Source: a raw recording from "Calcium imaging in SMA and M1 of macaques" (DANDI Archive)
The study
The authors express the calcium indicator GCaMP6f by AAV, preferentially in projection neurons, in deep layers of the supplementary motor area (SMA) or primary motor cortex (M1) of four rhesus macaques, and image them through an implanted gradient-index lens with a head-mounted one-photon miniscope, at rest or during arm reaching.

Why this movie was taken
It is one of many recordings made to compare activity across conditions; nobody chose it for what it shows. Awake female macaque F, 5 years old, SMA, at rest with no task or stimulus. Left: raw fluorescence, mostly out-of-focus glow. Right: same field, local dF/F above each pixel's 25th percentile in this clip, diffuse background removed, fixed scale 0 to +2.3%. GCaMP6f brightens as calcium rises with firing; fine speckle is noise, and tissue movement can outline vessels or steady spots. The clip is a 29.8 s excerpt (150 frames, 0.2 s apart, two raw frames averaged, pixels binned 4x4) of a recording of about 20 min, placed around one randomly chosen event from the authors' event table. Motion and bleaching are uncorrected, axes are swapped, and the scale is not recorded.

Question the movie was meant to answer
Which SMA neurons, if any, change their calcium signal at rest, when, and is there any relation in timing between cells?

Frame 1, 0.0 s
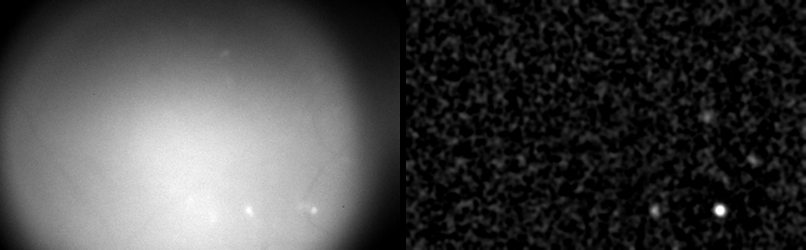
The tissue is the deep layers of a macaque's supplementary motor area, where projection neurons send output toward motor cortex, striatum, brainstem and spinal cord and, in other work, take part in preparing and sequencing movements. AAV has made some of these neurons express GCaMP6f. Each spike opens voltage-gated calcium channels, and the calcium that enters binds the sensor; the signal rises quickly but decays over hundreds of milliseconds, so a burst is smeared into one longer transient. The animal is awake without a task, so any activity is internally driven or tied to unrecorded small movements or arousal, and the question is which cells fire and whether they do so together.

At this moment the population is mostly quiet, with one clear exception. A neuron near the edge of the lens field is well above its own baseline, and it coincides with a compact bright spot in the raw fluorescence, as expected of a labelled soma. A second raw-bright cell beside it is only weakly elevated, so resting brightness, which also depends on expression and focus, does not predict activity. Two fainter patches toward the same side may be out-of-focus cells. Because the clip opens with the signal already high, the onset and any order among cells are unknown.

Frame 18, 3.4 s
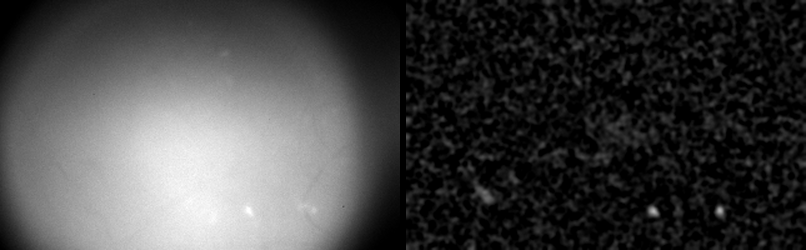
The edge neuron is coming down from its burst: its GCaMP6f signal falls steadily from display saturation to a modest elevation over about 3 s, halving in roughly 2 s, with no visible new rise. A single brief burst should clear faster in GCaMP6f, so its firing probably tapered off rather than stopping abruptly. Slow calcium extrusion or buffering by abundant sensor could also stretch the tail.

Its raw-bright neighbour does not follow this course. It rises further between 0.4 and 1.4 s while the edge neuron is already falling, then fluctuates, and by 3.4 s roughly matches the declining cell, which suggests its own continued firing rather than a shared burst. The two faint patches seen at the start fade, one within about 1 s and the one at the lens rim by about 1.6 s, so they were weak signals or the tails of earlier ones.

From about 3.0 s a faint elongated patch appears on the far side of the field and slides along the line of a dark blood vessel, while a diffuse central haze comes and goes. The tissue itself does not shift sideways at this time, so the patch is not a displaced outline, and a neuron's soma would not travel. It is probably something carried in the blood, such as a gap between red cells that lets more background light through.

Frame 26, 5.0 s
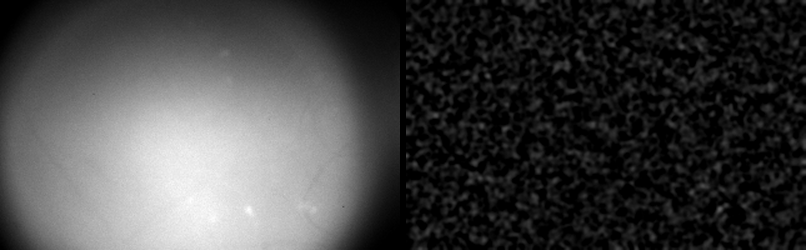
Both active neurons now return to baseline, leaving the visible population quiet. The edge neuron continues its slow decline, with small frame-to-frame fluctuations, and is only a trace at 5.0 s. Its neighbour fades over the same second or so and is lost in the noise by 4.8 s, slightly earlier. Both somata remain visible in the raw fluorescence, so falling calcium is likelier than cells leaving focus. Firing has probably dropped enough for extrusion to outpace entry; sparse spikes below the noise could persist.

The neighbour's firing, suggested earlier, therefore did not last. The similar endings could reflect a shared loss of drive, but one overlapping decline cannot separate that from coincidence.

The elongated far-side patch keeps travelling along its vessel and fades from about 4.0 s; the tissue holds still meanwhile, which favours something moving in the blood over a neuron firing. A diffuse patch near the edge neuron at 4.2–4.4 s is gone by 4.8 s: possibly brief out-of-focus activity, or a change in the vessel beside it.

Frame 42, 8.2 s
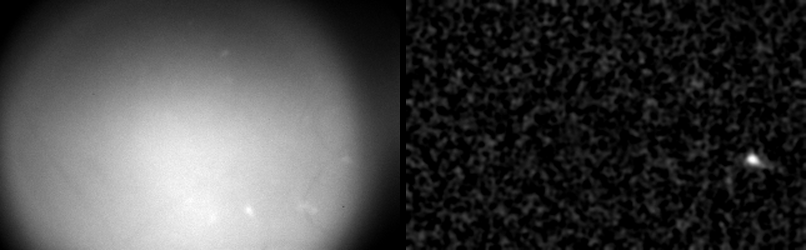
The neuron at the rim of the lens field has just fired strongly. Its soma is indistinguishable from noise at 7.6 s but near the top of the dF/F scale at 8.2 s, and a compact spot appears in the raw fluorescence where none was evident before. Such a fast rise suggests a burst of spikes opening calcium channels faster than the cell can clear calcium. It sits on one of the two patches seen faintly at the start of the clip and flickers at 5.8–6.0 s, so this cell was probably weakly active before. Movement cannot explain the burst, because the tissue holds still. A short tail on one side may be a proximal dendrite filling with calcium, but blur is possible.

Another neuron, in the central field, fires briefly earlier in this interval: its signal appears at 6.0 s, peaks at 6.2 s as a broad, soft-edged spot and is gone by 6.8 s, growing and fading in place. A few spikes in a slightly out-of-focus cell would be enough.

The edge neuron stays at baseline, so the rim burst is not shared with it. Its raw-bright neighbour, the brightest soma in the raw fluorescence, steps up slightly at 8.2 s. That rise is small and not visible above the display noise, so it is only a faint hint of shared drive.

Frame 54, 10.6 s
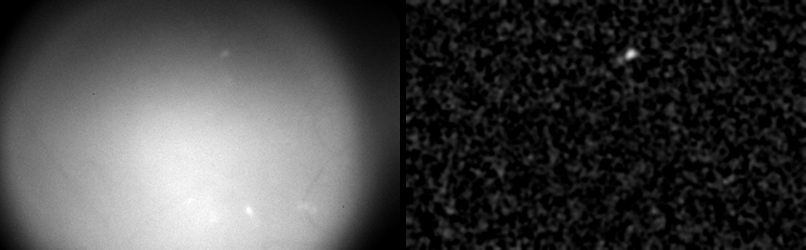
The third neuron finishes its burst and returns toward baseline, then a fourth, distant neuron fires. The third cell's GCaMP6f signal stays near its peak until about 8.6 s, drops quickly by 9.0 s, fades to a trace by 9.8–10.2 s and is lost in noise at 10.6 s; its raw spot fades too. It halves in about 0.6 s, faster than the edge neuron's roughly 2 s, which fits a compact burst that stopped, leaving pumps and exchangers to clear the calcium. The short tail fades by 8.8 s, before the soma does, as a thin dendrite would, though it is still faint enough to be blur.

The fourth neuron rises from noise to a strong signal between 10.2 and 10.6 s, in a soma already faintly visible in the raw fluorescence. Movement is unlikely, since other raw-bright somata stay steady. Its onset comes about 2 s after the third cell's, so they did not burst together; a single succession could easily be chance.

The brightest raw soma rises abruptly at 9.6 s and fades over about 0.8 s. The tissue is not displaced and steady bright structures do not change with it, so a few spikes are the likely cause, in a cell whose high resting fluorescence keeps its fractional change small.

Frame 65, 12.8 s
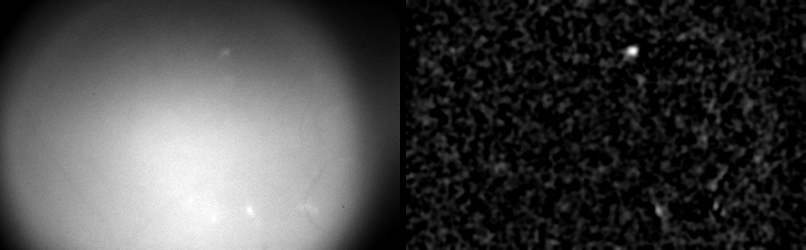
The fourth neuron keeps firing long enough to build a larger, longer calcium transient, while no other cell clearly joins it. Its GCaMP6f signal climbs steadily from 10.4 s to a peak at about 11.4 s, then falls to roughly half by 12.2–12.4 s without returning to baseline. A few spikes at onset would bring this sensor to its peak sooner, so the 1 s climb suggests that spikes kept adding calcium faster than it was cleared. The partial decline probably means firing has slowed. The third neuron shows at most a faint flicker at 11.0–11.2 s, too weak to suggest shared drive.

At 12.8 s the tissue probably shifts: the active soma is slightly displaced, a vessel sharpens in the raw fluorescence, and thin signals appear beside the brightest soma and along the vessel. These are better read as movement than as new firing, and the fourth cell's level at this moment is correspondingly less certain.

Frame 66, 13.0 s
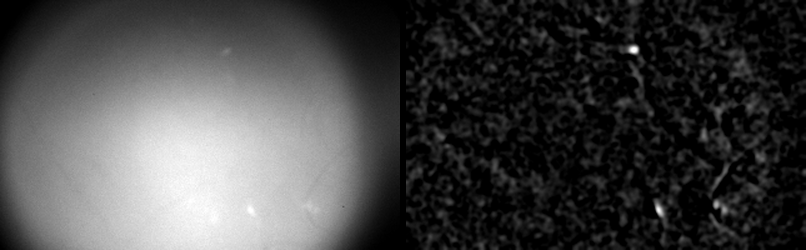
The brain tissue itself, rather than a new group of neurons, explains most of this change: it keeps sliding under the lens, strengthening the movement reading at 12.8 s. The fourth neuron and the brightest raw soma are displaced slightly in the same direction, and the latter's apparent dF/F rise sits as a thin sliver on its leading side, as a steady bright cell would give when it moves onto dimmer pixels. The vessel's outline extends at the same moment, and the small paired spots beside it fit a shifted edge better than two cells firing. A posture change, swallow or breath could move the cortex this way, but none was recorded.

The fourth neuron remains strongly elevated, so its calcium has not cleared, though displacement prevents judging whether it fired again. A faint line leading away from it appears along with the other outlines, so it is not good evidence of a calcium-filled dendrite. There is no convincing sign of shared firing.

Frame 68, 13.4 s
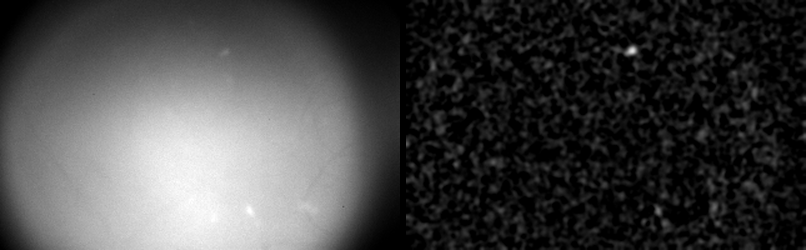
The cortex slides back to about where it was before the shift, and the apparent activity beside the vessel and the brightest raw soma collapses with it. That soma returns toward its earlier position over 0.4 s while its dF/F sliver shrinks to a trace, and the vessel outline and paired spots fade almost together. Real GCaMP6f transients in separate cells would be unlikely to end in such step with a displacement, so this settles the movement reading. A disturbance lasting well under a second fits a brief body or head movement, though none was recorded.

The fourth neuron alone stays clearly elevated, somewhat dimmer than at 13.0 s, so its signal does not depend on the shift. About 3 s after onset, this long elevation suggests that some firing continued past the peak, although slow calcium clearance could contribute. The faint line beside it has vanished with the other outlines, further weakening the dendrite interpretation. No other neuron convincingly joins it.

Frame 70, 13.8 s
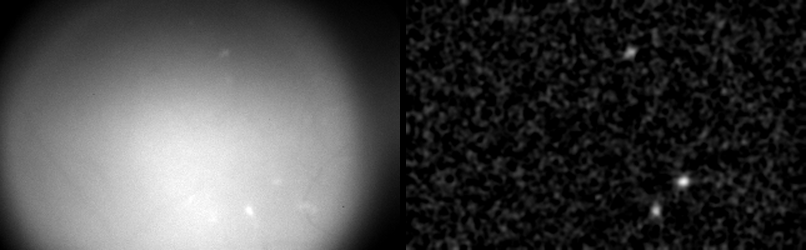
A neuron near the brightest raw soma has just begun to fire, the first convincing onset since the tissue shift. Its GCaMP6f signal is indistinguishable from noise at 13.6 s and strong by 13.8 s, and a compact spot appears with it in the raw fluorescence. Such a jump fits a burst of spikes driving rapid calcium entry. The vessel outline stays quiet and other somata barely move, so displacement is a poor explanation.

The brightest raw soma also rises, more gradually, from a trace at 13.4 s to a rounded signal at 13.8 s. It now fills out over the soma, unlike the earlier sliver, and the tissue is back in place by 13.6 s, so modest firing is the likely cause.

These two rises begin within about 0.2–0.4 s of each other. Shared input, perhaps linked to the preceding body movement, is possible, but one pairing between these cells could be chance, especially as the brightest soma rises often. The fourth neuron does not join: its signal keeps declining as calcium is cleared.

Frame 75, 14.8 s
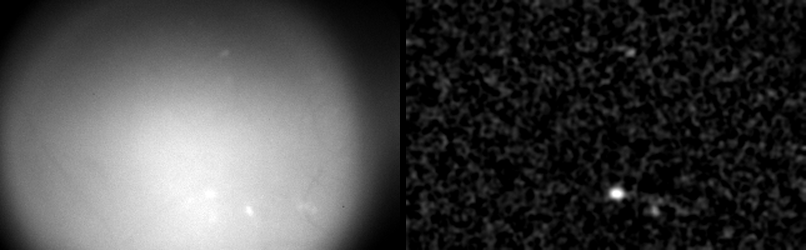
Another neuron, on the other side of the brightest raw soma from the one that fired at 13.8 s, has just burst hard. Its GCaMP6f signal goes from at most a trace at 14.6 s to display saturation at 14.8 s, and a compact spot appears in the raw fluorescence. So abrupt a rise suggests closely packed spikes; steady neighbouring somata make movement unlikely.

The cell that fired at 13.8 s has meanwhile fallen to a trace by 14.2 s and into noise by 14.4 s. That is as short as the central cell's transient at 6.2 s, and probably reflects a few spikes followed by prompt calcium clearance. The brightest soma declines more slowly and edges up again at 14.8 s. The tissue is no longer displaced, so this flickering residue is better read as intermittent firing than as movement. The fourth neuron keeps fading to a weak remnant. The new burst starts about 1 s after the last; the brightest soma's small rise is its only possible partner.

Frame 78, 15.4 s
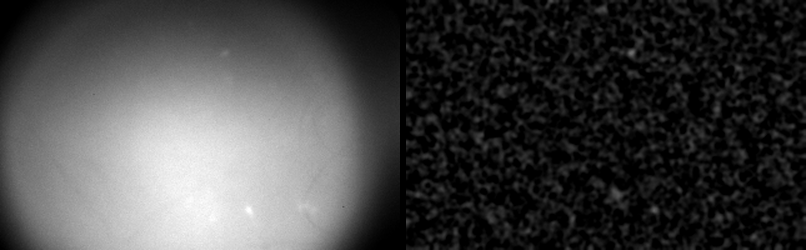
The neuron that burst at 14.8 s has stopped firing and cleared most of its calcium. Its GCaMP6f signal is highest at 14.8 s, falls at each step through 15.0 and 15.2 s, and is only a dim smudge by 15.4 s, about a quarter of its peak, while its spot in the raw fluorescence fades too. The decline starts at once, with no plateau, and half is gone in about 0.4 s, close to what the sensor shows after a short spike burst in other work. A brief, tightly packed burst followed by ordinary pumping and exchange is therefore enough to explain it. By contrast, the fourth neuron needed seconds to fade, which supports prolonged firing there rather than uniformly slow clearance in this tissue.

The brightest raw soma is highest at 15.0 s and falls back by 15.2 s. The tissue is not displaced in these frames, so a few spikes, close in time to the neighbour's burst, are likelier than movement. The fourth neuron hovers near noise. No other cell joins.

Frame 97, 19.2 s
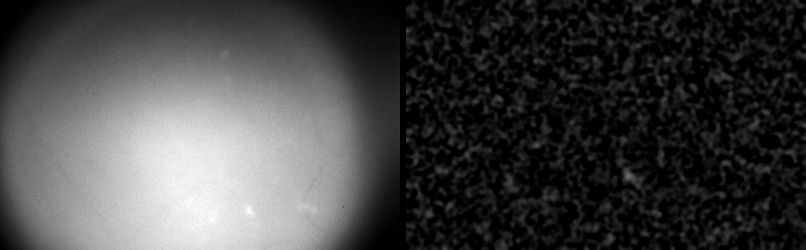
A neuron close to the cell that burst at 14.8 s fires next, and then the population falls nearly silent. Its GCaMP6f signal is absent at 15.4 s, strong at 15.6 s, still clear at 15.8 s and in noise by about 16.4 s: a brief burst promptly cleared. It is a separate soma, because the 14.8 s cell's fading spot lies more than a soma width away and is nearly gone. The two fired within about 0.8 s of each other, which could be chance. The 14.8 s cell loses its last trace by 16.0 s, and the fourth neuron's weak remnant sinks into noise by about 17 s, so pumps and exchangers have restored resting calcium in both, although isolated spikes could hide in the noise.

At 17.8 s the brightest raw soma and the rim neuron step up in the same frame and fade together over about 0.8 s. The tissue does not shift, and both signals sit on those somata, so a few spikes in each are likelier than movement. The brightest soma also rose slightly as the rim neuron burst at 8.2 s, so this second pairing is a modest hint of common input.

At 19.2 s a weak patch appears on the site of the 15.6 s burst: probably the start of renewed firing in that cell, but still dim.

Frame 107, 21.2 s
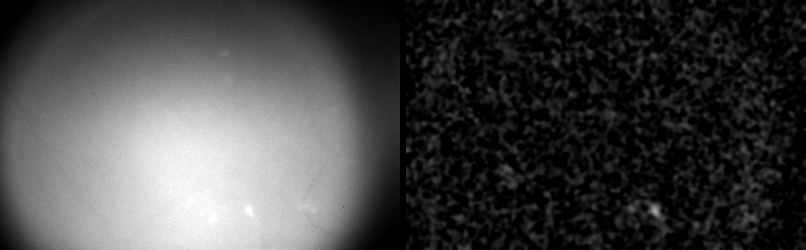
The neuron that fired at 15.6 s fires again, so the tentative patch at 19.2 s was a real onset. Its GCaMP6f signal grows into a compact, bright, soma-sized spot at 19.4 s, is lower by 19.6 s, a trace at 19.8 s and in noise by about 20.2 s. This second transient is somewhat larger than its first and halves in about 0.2–0.4 s, as a short burst whose calcium is soon cleared would. The same position and similar course argue for one cell bursting twice about 4 s apart.

The brightest raw soma flickers instead of producing one clear transient: it is weakly elevated at 19.6–19.8 s, lower at 20.0 s, up again at 20.4–20.8 s and strongest on the display at 21.2 s. The tissue is not displaced and the other steady bright spots do not flicker with it, so sparse intermittent firing is the better reading. At 21.2 s a diffuse haze also appears toward the vessel side of the field; a slight focus or blood-volume change could cause that haze. Because this soma rises so often, its overlap with the transient at 19.4 s is poor evidence of shared drive.

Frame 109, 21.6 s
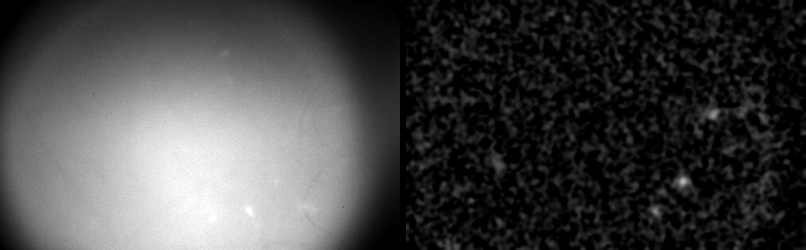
Two separate neurons start firing almost together, the closest match in onset between two clear transients so far. One, a short distance from the brightest raw soma, goes from a faint smudge at 21.4 s to a compact, strong GCaMP6f signal at 21.6 s, with a faint spot emerging in the raw fluorescence. It lies exactly where the 13.8 s cell fired, so it is almost certainly that neuron bursting again. A second, farther away, grows more weakly at the same site over the same frames. Rounded signals growing in place fit spike-driven calcium entry, and the tissue is not displaced. Shared input is possible, but sampling every 0.2 s cannot order the onsets, one pairing could be chance, and the weaker cell needs to persist.

The brightest soma stays elevated at 21.4 s and then dims, again compatible with a few spikes; it also rose with the nearby cell at 13.8 s. A small spot right beside it is clear at 21.4 s and already fading at 21.6 s: possibly a few spikes in yet another cell, though one such flash is weak evidence. The diffuse far-side patch lies along a small dark vessel, where changes in blood flow could make it come and go without any neuron firing.

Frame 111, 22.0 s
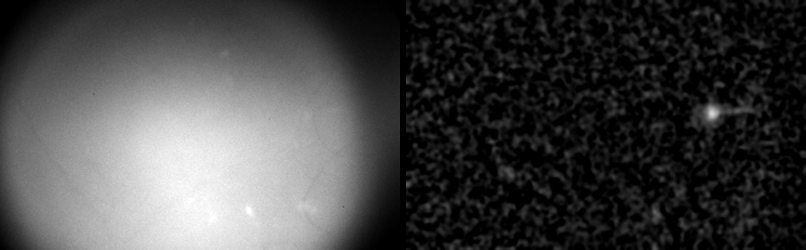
The two neurons that started almost together now follow opposite courses. The one near the brightest raw soma, stronger at 21.6 s, has halved or more by 21.8 s and is in noise at 22.0 s: probably a few spikes whose calcium was promptly cleared. The farther neuron persists, changes little at 21.8 s, then jumps to a strong, round GCaMP6f signal at 22.0 s. Its stepped growth suggests a few initial spikes followed by a denser burst. Their onsets may still have been related, but the main firing was not shared.

A thin, straight line now runs from the active soma for several soma widths. With other somata steady and no general outlining of vessels, a dendrite carrying back-propagating spikes and filling with calcium is plausible. It is absent at 21.8 s, though, and a local vessel edge remains possible, so it must persist and fade with the soma. The brightest raw soma meanwhile fades to a trace.

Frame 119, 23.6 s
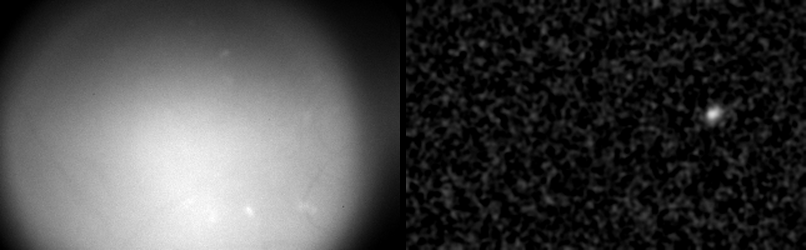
The farther neuron of the pair turns its stepped start into a sustained burst, then begins to recover, and no other cell convincingly joins it. Its GCaMP6f signal keeps growing from 22.0 s to a peak near display saturation at 22.8–23.0 s, then eases by 23.4 s and is clearly lower at 23.6 s. A climb of over a second again suggests spikes adding calcium faster than it was cleared. The tissue is not displaced at 23.6 s, so the drop is a real fall in calcium and firing has probably slowed.

The line beside the active soma stays along the same path from 22.0 to 23.2 s, weakening only briefly, and is lost by 23.6 s. Its brightness rises and falls with the soma and nothing comparable appears along that path at other times. That strongly favours a calcium-filled dendrite over a vessel edge; in mouse layer 5 neurons, trunk and soma calcium signals are likewise highly correlated (PMC6974354). The line is faint enough for noise to explain its frame-to-frame changes.

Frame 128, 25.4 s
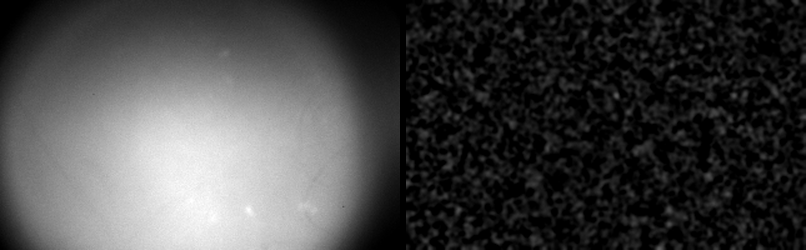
The neuron that fired the sustained burst now clears its calcium and falls silent, leaving no visible cell active. Its GCaMP6f signal declines in small steps from 23.6 s, is only a weak spot by 24.8 s and a trace at 25.2 s, and is lost in noise at 25.4 s. The raw-bright somata stay in place and the signal never rebounds, so this is a real fall in calcium. From its peak, it halves in about 1 s and recovers in about 2.5 s, far longer than the cell that burst at 14.8 s. Firing therefore probably tapered off, although a larger calcium load or slower extrusion could contribute.

The presumed dendrite does not reappear clearly during the decline. That fits a weak process dropping below noise before its soma, but does not prove it.

A diffuse patch in the central field at 24.2 s fades within a few frames and could be out-of-focus activity. Another, at 24.6–24.8 s, slides along the same far-side vessel as the patch at 3.0–4.0 s, with the tissue still, so it too is probably carried in the blood. No partner cell joins the decline, and the burst ends alone.

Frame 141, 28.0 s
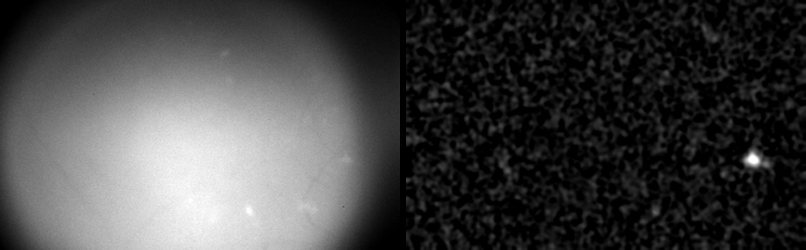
After more than 2 s with no convincing activity, the rim neuron fires a second strong burst. Its GCaMP6f signal is indistinguishable from noise at 27.6 s and at display saturation by 28.0 s, with no slow build-up, so closely packed spikes probably drove calcium in much faster than it could be cleared. A compact spot emerges with it in the raw fluorescence while the other somata hold their places, making displacement a poor explanation.

This is the third neuron, which burst at 8.2 s: the signal lies on exactly the same spot, reaches nearly the same height and shows the same short tail to one side. It has therefore fired two strong bursts about 20 s apart, with a weak rise at 17.8 s between, and the returning tail favours a proximal dendrite over blur.

The brightest raw soma steps up as the burst develops, between 27.8 and 28.0 s, by a small amount that shows only as a trace on the display. It also stepped up with this neuron at 8.2 and 17.8 s. Three pairings begin to suggest common input or a connection between these two cells, though the brightest soma rises at other times too and chance is not excluded. A diffuse patch at 26.2 s does not persist.

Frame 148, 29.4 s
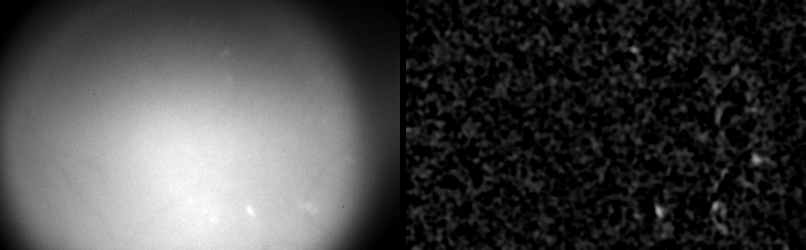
The rim neuron stops its burst and clears most of its calcium. Its GCaMP6f signal stays near saturation through 28.2 s, eases by 28.4 s, drops to roughly half or less by 28.8 s, and is a weak spot by 29.2 s. A short hold followed by a prompt fall fits a compact spike burst that ended, with pumps and exchangers then removing calcium. The burst at 8.2 s followed almost the same course, as expected of one neuron firing twice. The side tail fades before the soma, as a thin proximal dendrite would, but is too faint to exclude blur.

The brightest raw soma stays elevated until 28.4 s, falls by 28.6 s and is lost by 28.8 s, so its small rise ends a little before the rim cell's. With the tissue still, a few spikes overlapping the burst are the likely cause.

At 29.4 s the tissue shifts again. Vessel outlines, a sliver on the brightest soma and a slight displacement of the rim cell appear together, as at 12.8–13.0 s, so these are not new firing. Activity through the clip has been sparse, and most strong bursts stood alone; the repeated small rise of the brightest soma with the rim neuron is the one timing relation that recurs, and it is still tentative.

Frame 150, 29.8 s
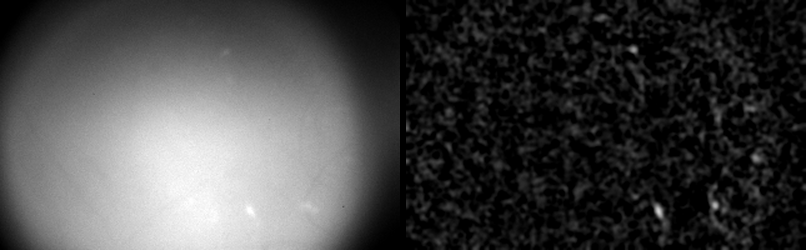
The cortex is still displaced as the clip ends, and no neuron convincingly starts a new burst. At 29.6 s a curved vessel outline runs from beside the rim neuron toward the paired spots, then mostly disappears by 29.8 s. The brightest raw soma keeps a narrow, elongated dF/F signal, and another raw-visible soma shows a small spot beside a dark edge at 29.6 s. Steady structures moving onto neighbouring pixels would produce all of these together. Unlike the shift at 12.8–13.4 s, this one has not visibly reversed: the spots outlast the vessel outline. A few spikes in the brightest soma therefore cannot be excluded, but need not be invoked.

The rim neuron dims further to a weak patch by 29.8 s, consistent with its remaining calcium being cleared, although displacement blurs its exact level. Its full return to baseline, and whether the other spots collapse as the tissue settles, fall outside the clip.

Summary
Projection neurons in deep SMA fire spikes that open calcium channels. GCaMP6f reports the calcium, and its signal falls as pumps and exchangers clear it. At rest, this population fired sparsely, mostly one cell at a time. An edge neuron was already high at 0.0 s and faded by about 5 s. Its neighbour, the brightest raw soma, was elevated until about 4.5 s and then made repeated small rises (9.6, 13.6–15.0, 17.8, 19.6–21.4 and 28.0 s), mostly with the tissue still. A rim neuron burst at 8.2 s and again at 28.0 s. A central cell fired briefly at 6.2 s. A fourth neuron rose at 10.4 s, peaked at 11.4 s and took until about 17 s to clear. One cell fired briefly at 13.8 and 21.4–21.6 s, another at 14.8 s, and its neighbour at 15.6 and 19.4 s. A further neuron rose with the 21.4 s event, peaked at 22.8–23.0 s and cleared by 25.4 s. Tissue shifted only at 12.8–13.4 s and from 29.4 s.

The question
The movie answers this partly. It clearly shows that individual SMA neurons change calcium without a task: nine sites gave convincing transients, three of them at least twice with clear or strong events, plus weaker candidates. Timing between cells is not settled. Most strong bursts stood alone, separated by lulls such as 16.4–19.2 s. Two clear transients began together at 21.4 s, once, and then diverged. The brightest raw soma stepped up slightly with all three rises of the rim neuron after the opening seconds (8.2, 17.8 and 28.0 s) that were clear of noise. That exceeds what shifting one trace in time usually gives, but the pair was picked from many, so it is suggestive only. I saw no population synchrony or repeated order, but 30 s is too short to exclude it. A steadily firing cell could be hidden by the baseline, and isolated spikes by noise: in mouse cortex, typical population imaging detects only a minority of one- and two-spike events (PMC8060029).

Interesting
First, transient durations differed greatly: the 14.8 s burst lost half its signal in about 0.4 s and the rim bursts in about 0.6 s, while the edge neuron took about 2 s and the fourth neuron stayed elevated for about 6 s. This probably reflects brief versus prolonged firing, perhaps in different cell types. I am confident of the difference but not of its cause; spike deconvolution, or simultaneous electrophysiology with cell-type labelling, could test it.

Second, a straight line beside the active soma stayed along one path from 22.0 to 23.2 s, rising and falling with the soma. It is probably a dendrite filled with calcium, perhaps by back-propagating spikes. My confidence is fairly high for a process of that cell, lower for the mechanism. Averaging more bursts after motion correction, or two-photon imaging, would help.

Third, the pairing of the rim neuron with the brightest raw soma could reflect common input, or shared drive by small body movements, since no tissue shift accompanied it. Confidence is low. The full 20 min recording, with cell traces after motion correction and video or EMG, could show whether it repeats and whether firing follows movement.

